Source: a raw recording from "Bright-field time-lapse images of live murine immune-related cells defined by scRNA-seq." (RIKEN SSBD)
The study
The depositors filmed single live mouse cells, then isolated each with an automated cell picker and assigned its type by single-cell RNA sequencing. One set covers three cell lines (T cell, leukemia, hematopoietic progenitor), apparently imaged as a mixture (inferred from the file name); another covers primary blood mononuclear cells.

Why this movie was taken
It is one recording of many in a collection linking label-free images to sequencing-defined cell types. This cell was assigned to the hematopoietic progenitor line. Greyscale bright field, Nikon Ti2-E inverted microscope, 20x objective, one focal plane; brightness is optical contrast and depends on focus, with no reporter. 30 frames, 1 min apart, 0 to 29 min. The field is a 32 x 32 µm crop, enlarged 4x to 0.08 µm per pixel, with fixed contrast and no frames dropped or averaged. The crop appears re-centred on the cell in each frame (inferred), so travel across the dish cannot be read. No treatment, stimulus or control is recorded; medium, temperature and substrate are unknown.

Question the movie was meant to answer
No specific question is stated for this cell; what do its shape, outline and internal texture look like over 29 min, and do they change?

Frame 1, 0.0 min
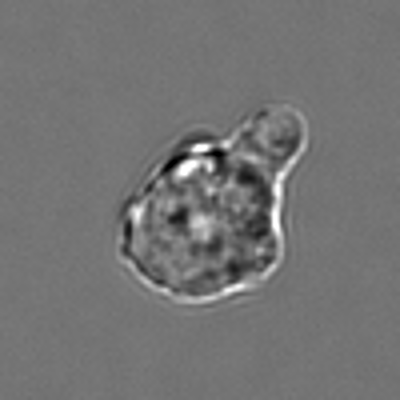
This is a single mouse haematopoietic progenitor-line cell, identified by its transcriptome after filming. Cells of this kind typically have a large nucleus in a thin rim of cytoplasm, and an actomyosin cortex beneath the membrane sets their shape. Where the cortex weakens or detaches, internal pressure can push out a rounded bleb; where actin polymerises against the membrane, the cell extends a lamellipodium or pseudopod. In motile leukocytes, myosin contraction at the rear balances such protrusion. With no stimulus recorded, the movie probes the cell's spontaneous behaviour: whether its outline and interior are stable or remodelling over half an hour.

The cell is already polarised in shape. Its body is about 12 to 13 µm across and carries one blunt, knob-like protrusion about 4 to 5 µm wide, joined by a broad base. The knob looks smoother and has less contrast than the granular body, so it probably holds mostly cytosol and few large organelles. A single frame cannot distinguish a bleb from a pseudopod or a trailing uropod. The mottled body probably combines nucleus, vesicles and mitochondria, but no nuclear boundary is clear. A highly refractile patch lies at the margin beside the knob, perhaps a thick membrane fold or vesicle cluster, though focus could exaggerate it. The continuous outline gives no sign of lysis.

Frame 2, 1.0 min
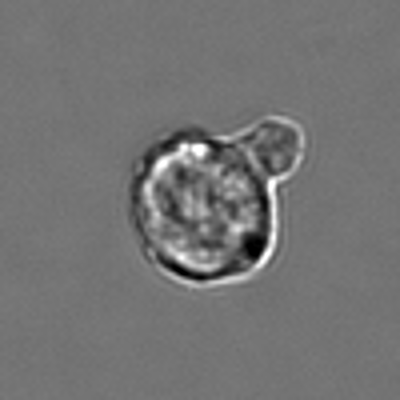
The progenitor cell pulls itself into a rounder shape within one minute, probably because myosin tension in its cortex rose or its hold on the substrate loosened. The angular corners and flattened sides of the body smooth out, and it narrows from about 13 to 11.5 µm across. A cell that rounds up usually also thickens, which would fit the stronger rim contrast, although a focus shift could produce that too.

The knob persists without growing and becomes more bulb-like. A curved boundary now runs across its base, continuing the outline of the body. That favours a bleb-like compartment, with cortex remaining beneath the detached membrane, over an actively advancing pseudopod; a uropod, or the body edge overlapping the knob in projection, remains possible.

The refractile patch becomes more compact, and a dark spot appears at the margin on the side away from it, perhaps a vesicle or dense organelle moving into focus. The interior texture is rearranged, but the intact outline still gives no sign of lysis.

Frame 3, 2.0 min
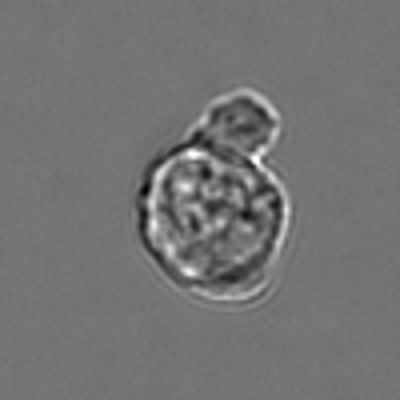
The progenitor cell keeps its rounded body but remodels its surface, and the knob now sits about 30 to 40 degrees farther round the body. The whole cell may have rolled, or the knob may have travelled along the cortex. The internal granules are too rearranged to choose between these.

The knob is now broader, about 6 µm across, with a more angular outline and a more textured interior. An expanding bleb held only by fluid pressure should be smooth and round, so this probably means an actin cortex has reassembled beneath its membrane. Blebs in other cells typically retract within a minute or two, so its persistence weakens my bleb reading and keeps a uropod-like extension possible.

Nearly opposite the knob, a smooth, shallow crescent roughly 1 µm deep now separates the outer membrane from the body's darker edge. This may be a new bleb, or a thin lamella. The marginal dark spot is gone, so it was a transient or focus-dependent feature.

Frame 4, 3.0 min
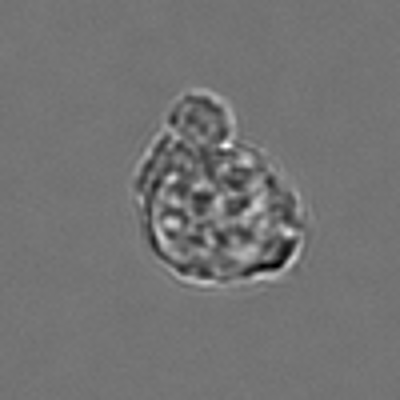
The progenitor cell gives up its rounded shape and remodels its surface at several places at once, so the rounding at 1 to 2 min was temporary. The body widens to about 13.5 µm and becomes angular. A thin flap now lies along the shoulder beside the knob, and a small swelling and a sharp corner appear on the opposite flank. The crescent opposite the knob is no longer distinct, as expected if a shallow bleb retracted within a minute, though rotation could have carried it to the new corner. Such scattered, short-lived changes suggest local shifts in cortical tension and attachment, or ruffling. They occur while the cell moves fast along one axis: against the faint fixed pattern of the background it travels about 17 µm in this minute, by crawling or carried loosely by fluid.

The knob swings roughly 25 to 30 degrees round the body, toward the trailing side, rounds up and narrows to about 5 µm. It keeps its granular interior, and the refractile cleft at its neck moves with it, probably a membrane fold. Its persistence again argues against a simple bleb. The body's granules look coarser, but focus could explain that.

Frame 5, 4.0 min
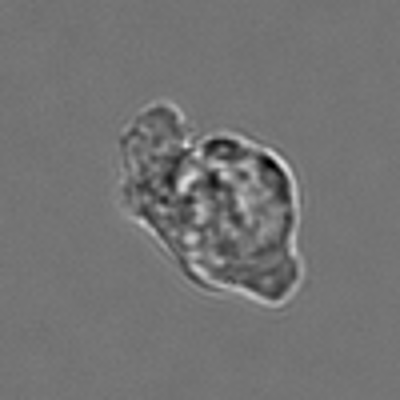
The progenitor cell stretches along one axis and becomes clearly polarised, growing from about 16 to 19 µm end to end. The compact knob is replaced by a broad, low-contrast lobe about 9 µm across, apparently formed as the knob spread and merged with the flap beside it. Its faint, uneven edge and fine texture suggest thin, actin-supported cytoplasm; a bleb inflated by pressure would more likely be smooth and round. Refractile spots still mark the notch where the lobe meets the body.

At the other end, the sharp corner seen at 3 min is probably what has drawn out into a blunt tip 3 to 4 µm wide. Against the fixed background pattern, the cell has travelled about 15 µm in this minute, broadly toward the tip and away from the lobe. The tip is therefore on the leading side and the lobe trails, which keeps a uropod-like reading of the former knob open. This also shows a main axis beneath the scattered remodelling. The cell may be crawling, with the tip as a brief leading pseudopod, or it may be carried by fluid while the lobe drags behind; the outline alone cannot separate these.

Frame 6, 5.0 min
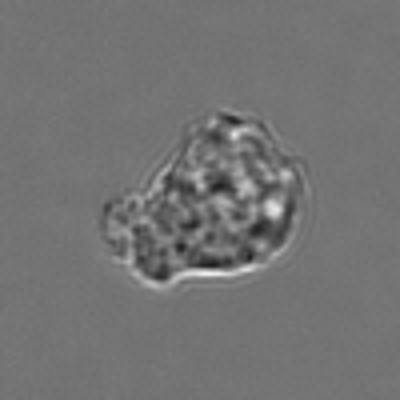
The progenitor cell loses the stretched, two-ended shape of 4 min, shortening from about 19 to 16.5 µm and becoming roughly triangular. The blunt leading tip is gone and a smoothly rounded margin lies on that side, so the cell probably drew it in by cortical contraction, and that extension was brief. The cell's travel also slows, from about 15 to 8 µm per minute. Lost forward extension or added drag from adhesion could explain that, though flow could have weakened instead.

The broad trailing lobe has also shrunk. If the pair of small, granular lobes now at one corner is its remnant, it has swung about 50 degrees round the body and still lies on the trailing side; it could instead have collapsed while new lobes formed nearby. The refractile notch is no longer evident, and a nearly straight flank runs from these lobes to a new, folded apex. So the shape of each end changes within a minute, and polarity of form looks unstable.

Faint thin borders along this flank and the opposite shoulder may be lamellae at the start of spreading, although defocus could mimic them. The finely mottled interior would fit a flatter cell, but a focus change could explain that as well.

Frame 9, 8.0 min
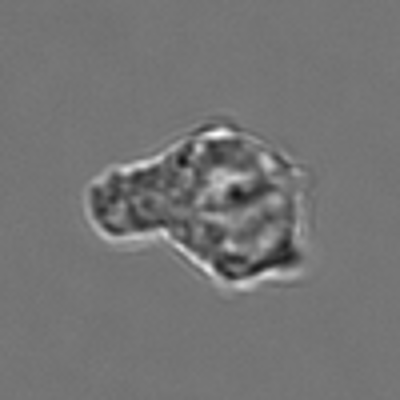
The progenitor cell consolidates one protrusion and holds it for about three minutes, so polarity lasts longer than I suggested at 5 min. The paired lobes give way to a single knob by 6 min. By 8 min this is a blunt, finger-like extension about 5 µm wide and 6 µm long, swung roughly 30 degrees round the body.

The extension now opens broadly into the body, and fine granules fill both it and the neck, so organelle-bearing cytoplasm probably extends into it. That argues further against a fluid-filled bleb. Meanwhile the cell travels about 8 to 9 µm per minute against the fixed background pattern, with the extension on the trailing side. An organelle-rich uropod, as in motile leukocytes, or a tail dragged by a weak attachment therefore fits better than a leading pseudopod.

The body rounds to about 11.5 µm at 7 min and briefly bears a 2 µm bud opposite the extension, on the leading side. The bud is gone by 8 min, when the body turns angular with straight flanks, suggesting membrane pulled taut between corners. Smoother, broad patches in the body could be the nucleus, though focus could produce them.

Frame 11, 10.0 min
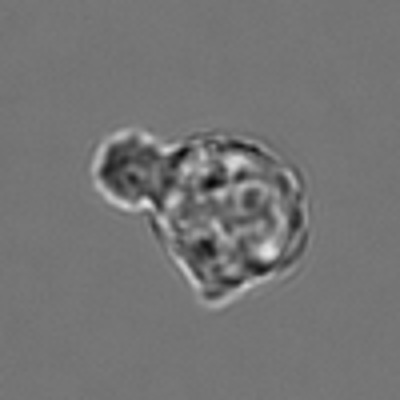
The progenitor cell keeps its protrusion but reshapes it from a finger into a bulb, narrowing the neck to about 4.5 µm beneath a head nearly 6 µm wide, most clearly between 9 and 10 min. Local actomyosin contraction at the neck is a likely cause, though cytoplasm shifting into the head would look similar. The knob swings roughly 20 degrees and stays finely granular, with less contrast than the body. The swing brings it almost directly behind the moving cell, which still travels about 8 to 10 µm per minute. Its five-minute persistence and trailing position both suit a uropod-like extension, although drag on a passively carried cell could also turn it to the rear.

The body rounds at 9 min, leaving a thin, straight-edged membrane skirt about 2 µm wide that ends in a sharp corner. This supports my idea of membrane held taut, probably by adhesion at that corner. By 10 min granular material reaches the corner, as if cytoplasm filled the skirt, although focus may contribute. A 1.5 µm bud beside the neck at 9 min is gone a minute later, as a small bleb would be.

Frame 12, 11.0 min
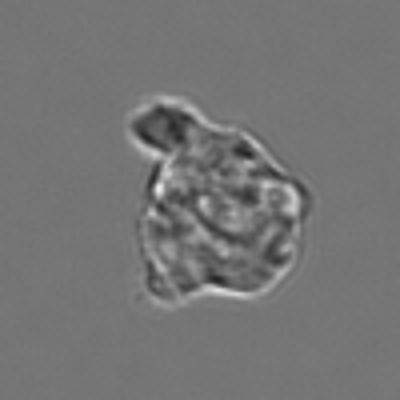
The progenitor cell reopens its constricted protrusion on one side, so the tight neck of 10 min was brief. The outer side of the neck now runs in a smooth slope into the body, while a sharp notch remains on the other side. The head flattens from a bulb into a tapered lobe, as if neck tension relaxed and cytoplasm flowed back, though tilting of the cell could look similar.

The protrusion swings about 30 degrees round the body, and the opposite-side corner shifts roughly 20 degrees in the same sense. This shared movement favours rotation of the whole cell over a knob travelling alone along the cortex. The corner itself blunts into a lobe about 3 µm wide beside a newly concave margin, so the taut membrane has probably slackened, perhaps as adhesion loosened.

A curved dark line several micrometres long now crosses the body. It could be a nuclear edge or a surface fold; the softer granule contrast may reflect focus.

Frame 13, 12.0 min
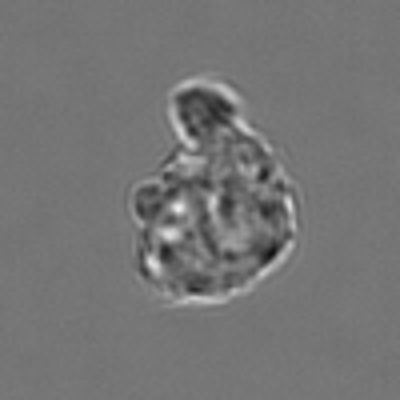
The progenitor cell turns again while drawing in its opposite corner. The protrusion swings roughly 25 to 30 degrees round the body, and the curved dark line inside appears to turn by a similar amount in the same sense, keeping a bright spot beside its end. If this is the same structure, it strengthens the case for whole-cell rotation over a knob sliding along the cortex. The line borders a smoother area, so a nuclear edge is plausible, though a surface fold that turned with the cell would look alike.

The corner lobe does not simply follow: that margin becomes rounded, leaving only a thin sliver at its edge, as if cortical tension drew in the loosened membrane. A new bud, about 2 to 2.5 µm wide, appears on the flank beyond the notch. It lies too far round to be the old lobe carried by this rotation, so it is probably a new bleb or small protrusion. The main protrusion stays about 5 µm wide, notched on one side and sloping into the body on the other.

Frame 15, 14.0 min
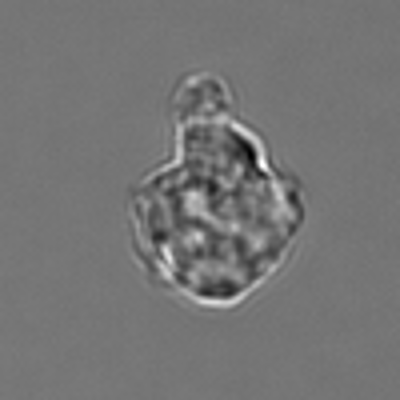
The progenitor cell splits its protrusion into two tiers, a small distal bulb on a broad collar, while its overall length stays near 18 to 19 µm. At 13 min a boundary cuts across the base of the knob and the shoulder behind it swells. By 14 min the bulb is only about 4 µm wide, low in contrast and marked off by a refractile line, above a straight-sided, granular collar. Local cortical contraction at that line, with cytoplasm collecting behind it, is a likely cause. A fold or overlap seen in projection would look similar.

The bud on the flank gives way at 13 min to a broad, smooth bulge with a refractile streak inside, and by 14 min the bulge has largely subsided. Thin fringes about 1 to 2 µm wide then edge both flanks, perhaps small blebs or lamellae.

The protrusion stops swinging, yet the dark line in the body, if it is the same structure, tilts back by roughly 30 degrees or more, against the turn seen at 12 min. This weakens my rigid whole-cell rotation reading; the interior may turn partly independently, or a different fold may have come into focus.

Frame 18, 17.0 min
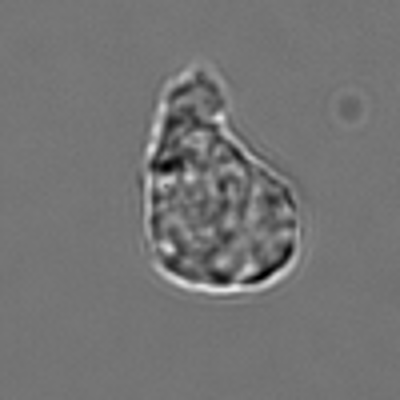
The progenitor cell nearly empties its protrusion and then refills it, keeping it on the same side of the body. At 15 min the body rounds up and a dark arc closes off the base of a low-contrast knob. By 16 min only a bud about 3 µm wide remains, on a thin cap of membrane stretched over the rounded body. Cortical contraction probably drew granular cytoplasm back, though tilting could contribute.

By 17 min the arc is broken up and granules fill a tapered cone, making the cell pear-shaped and about 18.5 µm long. Cortical tension at the base probably relaxed, letting cytoplasm return. A ruffled flap at 15 min and thin flank fringes are gone, leaving a smooth, broad opposite end. Against the fixed background pattern the cell advances about 11 to 14 µm per minute with this broad end on the leading side and the protrusion trailing obliquely. That is the orientation of a leukocyte with a uropod, although a passively carried cell dragging a tail would look alike.

The dark line in the body can no longer be followed, so my suggestion at 14 min that the interior turns independently remains unsupported.

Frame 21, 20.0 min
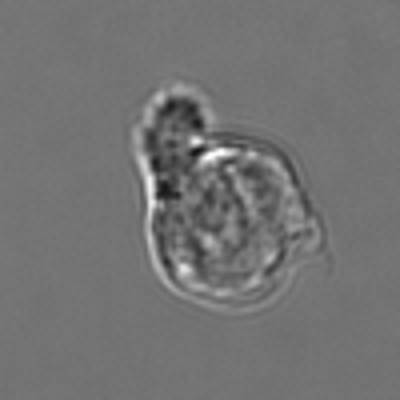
The progenitor cell keeps its protrusion on the same side while changing it from a tapered cone into a finger, so this polarity outlasts large changes in shape. At 18 min the cone becomes a ragged, faint tip, and at 19 min a narrow, grainy knob emerges. By 20 min it is a smooth-edged finger about 5.5 µm wide, with a sharp notch on one side. Cytoplasm may have drained and returned over a persistent actin cortex, but its switch from faint to dark could also come from the tip moving through focus.

Dark granules stay at the outer base of the protrusion, arguing against much whole-cell rotation now. The opposite, leading end forms a sharp corner at 18 min, which rounds off by 19 min. In that minute the cell's travel drops from about 9 to 3 µm, then recovers to nearly 10 µm in the next, as if adhesion briefly held it. At 20 min a small flap with a thin thread juts from that flank, perhaps membrane still tethered, like a retraction fibre. The body shows a round inner contour inside a thin outer margin, possibly the nucleus or the body edge within a lamella.

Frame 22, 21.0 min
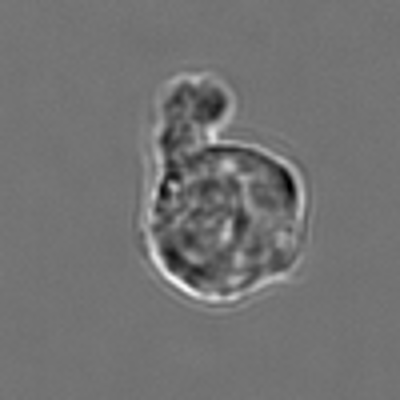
The progenitor cell draws in its loose margin while reshaping the tip of its protrusion, without losing polarity. The flap and thread on the far flank are gone, leaving only a blunt corner, and the body narrows from about 14 to 12.5 µm. Cortical contraction after an adhesion released would explain this, though no detachment was seen directly.

The double contour of 20 min is replaced by a single sharp rim with granules close beneath it. This makes the nuclear reading of that contour less likely; it was probably the body edge inside a thin margin, although the rim's reversed contrast shows that focus or cell height also changed.

The finger's head widens to about 6 µm, becomes two-lobed and leans over the notch, above a neck about 4 µm wide. Neck tension pushing cytoplasm forward, or uneven actin growth at the tip, could produce this. The granules at the outer base and a pale line inside the body stay roughly in place, again arguing against much whole-cell rotation.

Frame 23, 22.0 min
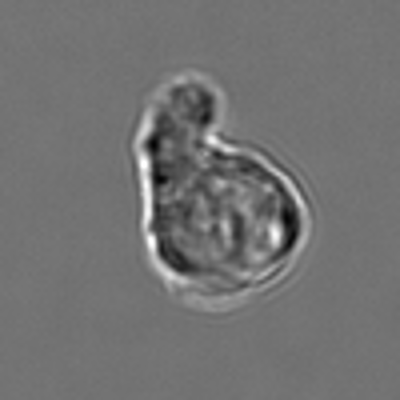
The progenitor cell broadens the base of its protrusion while keeping its polarity, so the narrow neck of 21 min was brief. The neck widens from about 4 to 5.5 µm and the two-lobed head becomes a single rounded tip. Granular material now fills a shoulder along the outer side, where the flank straightens from shoulder to body. Neck tension probably eased, letting cytoplasm enter the base while cortical tension pulled that flank straight; tilting could contribute.

At the opposite end, the blunt corner smooths away and a faint, smooth crescent about 1.5 µm deep and 7 µm long appears outside the body's edge. It could be a shallow bleb or a thin lamella, so the margin drawn in at 21 min did not stay closed.

A paired pale and dark streak in the body stays almost in place, so the outline is changing with little whole-cell rotation. The streak's identity is unclear.

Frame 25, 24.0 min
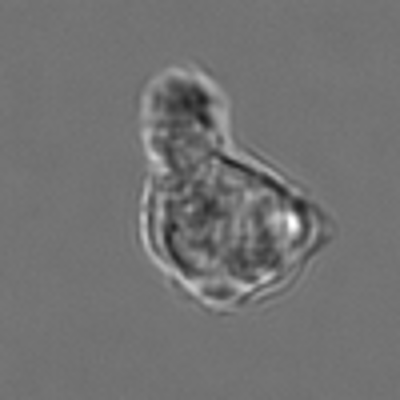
The progenitor cell moves its loose membrane from place to place while keeping its main protrusion and its length of about 19 µm. At 23 min the notch-side flank pulls straight and a granular flap extends about 3 µm beyond the body's edge. By 24 min the flap has shrunk to a thin, pointed corner at the end of the taut flank. Cytoplasm probably drew back from membrane still held by adhesion, although the flap could also have tilted out of focus.

The shallow crescent opposite the protrusion is gone at 23 min. By 24 min a smooth band about 1.5 to 2 µm wide runs along the outer flank, with a small pocket at the far end. Blebs or thin lamellae would both fit. The outer shoulder gives way to a notch, leaving a neck about 4.5 µm wide below a broader head, so the base has probably contracted again.

A refractile spot, perhaps a vacuole or lipid droplet, stays on the same side of the body. This again argues for surface remodelling with little whole-cell rotation.

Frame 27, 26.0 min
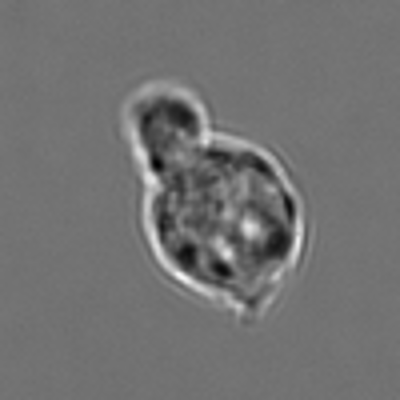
The progenitor cell rounds its body and gathers its loose membrane toward the end opposite the protrusion, restoring a two-ended shape. The taut flank beside the notch first bulges into a shoulder at 25 min, then becomes smoothly convex by 26 min. The marginal bands and far-end pocket give way to a single sharp outline around a body about 12.5 µm wide. Stronger cortical contraction, with cytoplasm pushed back under that flank, would explain this, though a focus shift contributes to the stronger contrast.

The pointed corner shifts about 15 degrees, then by 26 min a short tip sits some 55 degrees farther round. The protrusion barely swings, and slightly the other way, so the corner was re-formed or slid rather than carried by whole-cell rotation. Between 25 and 26 min the cell's travel almost stops, at about 2 µm after roughly 14 µm in the minute before. That suggests adhesion briefly holds the cell, and the tip may be tethered membrane, though a lull in fluid flow would also stop a passively carried cell.

The protrusion narrows to a finger at 25 min and reopens into a round head. The refractile spot I used as a landmark fades at 25 min; two differently placed spots appear later, so it was weak evidence against rotation.

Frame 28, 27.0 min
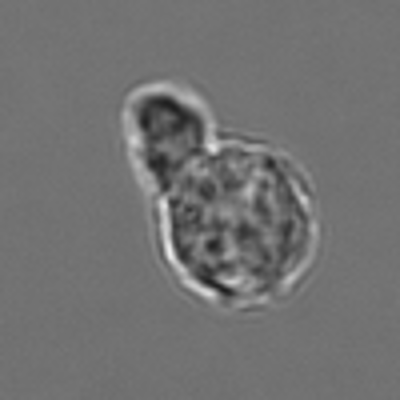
The progenitor cell draws in the short tip opposite its protrusion and becomes almost circular in the body, still about 12.5 µm wide, so that membrane was another brief extension. Cortical tension pulling it back after adhesion loosened is a likely cause, although the tip could have tilted out of focus. The cell also moves off again, about 13 µm in this minute after its near stop, which fits a released attachment. At the same time, a faint, smooth crescent about 1.5 to 2 µm deep appears between an inner contour and the outer edge on the far flank. A shallow bleb or a thin lamella would both fit, so loose membrane seems to shift round the body more than disappear.

The protrusion keeps its direction and a neck about 5.5 µm wide, but its round head becomes more tapered. It now looks darker and more distinct from the body, perhaps because less cytoplasm is continuous through the neck. The large dark and refractile patches of 26 min give way to fine mottling, probably partly through focus, so those patches cannot be taken as stable organelles.

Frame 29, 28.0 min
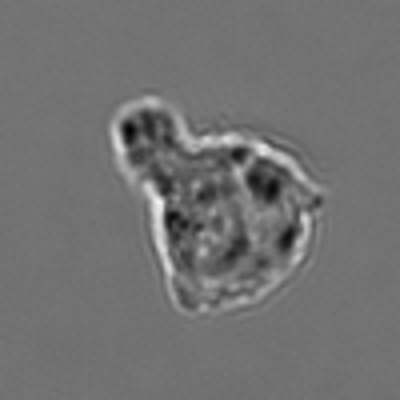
The progenitor cell gives up its near-circular body within a minute and becomes angular again, so the rounding at 27 min was as brief as earlier episodes. The outer flank straightens toward a new blunt corner, while a sharp tip about 1 µm long forms where the smooth crescent lay. The crescent's membrane was probably pulled into that tip by local adhesion and cortical tension, more like a lamella than a bleb, though a retracting bleb beside a new tip would look similar.

The protrusion keeps its direction but shortens by roughly 1.5 µm, and its notch opens into a gentle curve. Granular material now runs through a neck about 4.5 µm wide into the body. This revises my suggestion at 27 min that cytoplasmic continuity was decreasing, unless it was only masked.

Coarse dark spots and a pale line across the body replace the fine mottling. They could be vesicles and a nuclear edge or fold, but a focus change could reveal them as easily as movement.

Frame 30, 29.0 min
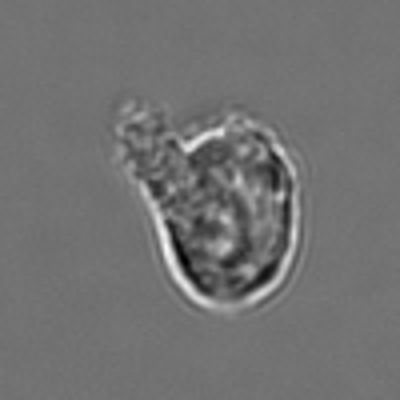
The progenitor cell draws in its loose membrane and returns to a smooth pear shape, still about 19 µm long. The short tip and blunt corner are gone within a minute, and the body narrows from about 12.5 to 11.5 µm. Higher cortical tension after local adhesions let go is a likely cause. A thin fringe, about 1 µm wide, now edges the shoulder beside the re-sharpened notch, perhaps ruffling membrane or small blebs.

The protrusion keeps its direction, but its smooth outline turns faint and ragged, as at 18 min, before the finger re-formed. It may have thinned and ruffled as dense cytoplasm drained back, or its tip may have moved out of focus.

The pale line and neighbouring dark arc in the body stay nearly in place, arguing against much rotation; a nuclear edge or fold remains possible.

Over 29 min the cell remodels its margin minute by minute while travelling roughly 300 µm, almost in a straight line. From about 4 min its protrusion stays on the trailing side, and it now lies almost directly behind. That fits a uropod-like rear or a tail dragged by weak adhesion; whether the cell crawls or is carried by fluid is not settled.

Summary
This haematopoietic progenitor-line cell keeps remodelling its outline without a recorded stimulus, while its margin shows no sign of rupture. Actomyosin tension, internal pressure, actin growth and local adhesion probably compete to set its shape, though none was measured. At 0 min the body, 12 to 13 µm across, carries one knob. The cell rounds at 1 to 2 min, stretches to about 19 µm with two opposed extensions at 4 min, then shortens into a triangle at 5 min.

A single protrusion consolidates by 6 to 8 min and swings round the body until about 12 min. It then stays on the same side, drifting by about 50 degrees by the end, while its shape cycles: two-tiered at 14 min, reduced to a bud at 16 min, refilled at 17 min, finger-like at 20 to 22 min and ragged at 29 min. Meanwhile, crescents, flaps and corners on the body come and go within a minute or two.

A faint fixed pattern in the background shows that the cell also travels, about 300 µm in 29 min and almost straight, with near stops at 18 to 19 and 25 to 26 min. From about 4 min the protrusion trails, so it marks the rear relative to this motion.

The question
The movie answers the question partly. It clearly shows that the outline changes: the knobbed cell of 0 min becomes triangular at 5 min, two-tiered at 14 min, finger-bearing at 22 min and pear-shaped at 29 min. The body stays about 11 to 14 µm wide, with most later lengths near 18 to 20 µm. The projected area is about 150 to 180 µm² up to 19 min and 180 to 195 µm² afterwards; part of that rise may be a wider optical rim, so form clearly varies more than size.

The interior is granular throughout, and its texture varies, but one focal plane cannot separate organelle movement from focus or tilt. No nuclear boundary was established. Three other progenitor-line cells viewed for comparison are mostly rounder and lack a long-lived knob, although one forms a blunt knob near its end, and a T-line cell changes shape even more. The persistent knob therefore does not mark the progenitor type.

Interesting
1. The cell's protrusion trails as it travels about 10 µm per minute, and persists even after shrinking to a bud at 16 min. I am fairly sure of its position but not of the propulsion. The three other progenitor-line cells move in much the same direction, whereas one T-line and one leukaemia cell do not, so fluid flow probably carries weakly attached cells; plate drift is not fully excluded. Primitive haematopoietic cells can form uropods when they migrate (PMC2794375), and T cells held by the rear move downstream in flow (PMC10651737). Tracer beads, controlled flow, and labelled myosin and CD44 or ERM proteins would separate a uropod from a dragged tail.

2. The protrusion alternates between faint or ragged and dense, granular states (16 to 20 and 28 to 29 min). Cytoplasm may drain and refill as neck tension changes. My confidence is low to moderate because focus could mimic this. Z-stacks with cytosolic, F-actin and myosin labels would help, followed by myosin inhibition.

3. The body's loose margin moves among flaps, crescents and corners within a minute or two (20 to 28 min). The near stops at 18 to 19 and 25 to 26 min coincide with changing corners or tips on the leading side, so brief adhesions may hold this membrane. The turnover is clear, but two pauses are too few to prove the link. Faster membrane and actin imaging would separate blebs from lamellae; comparing adhesive with non-adhesive substrates would test adhesion.

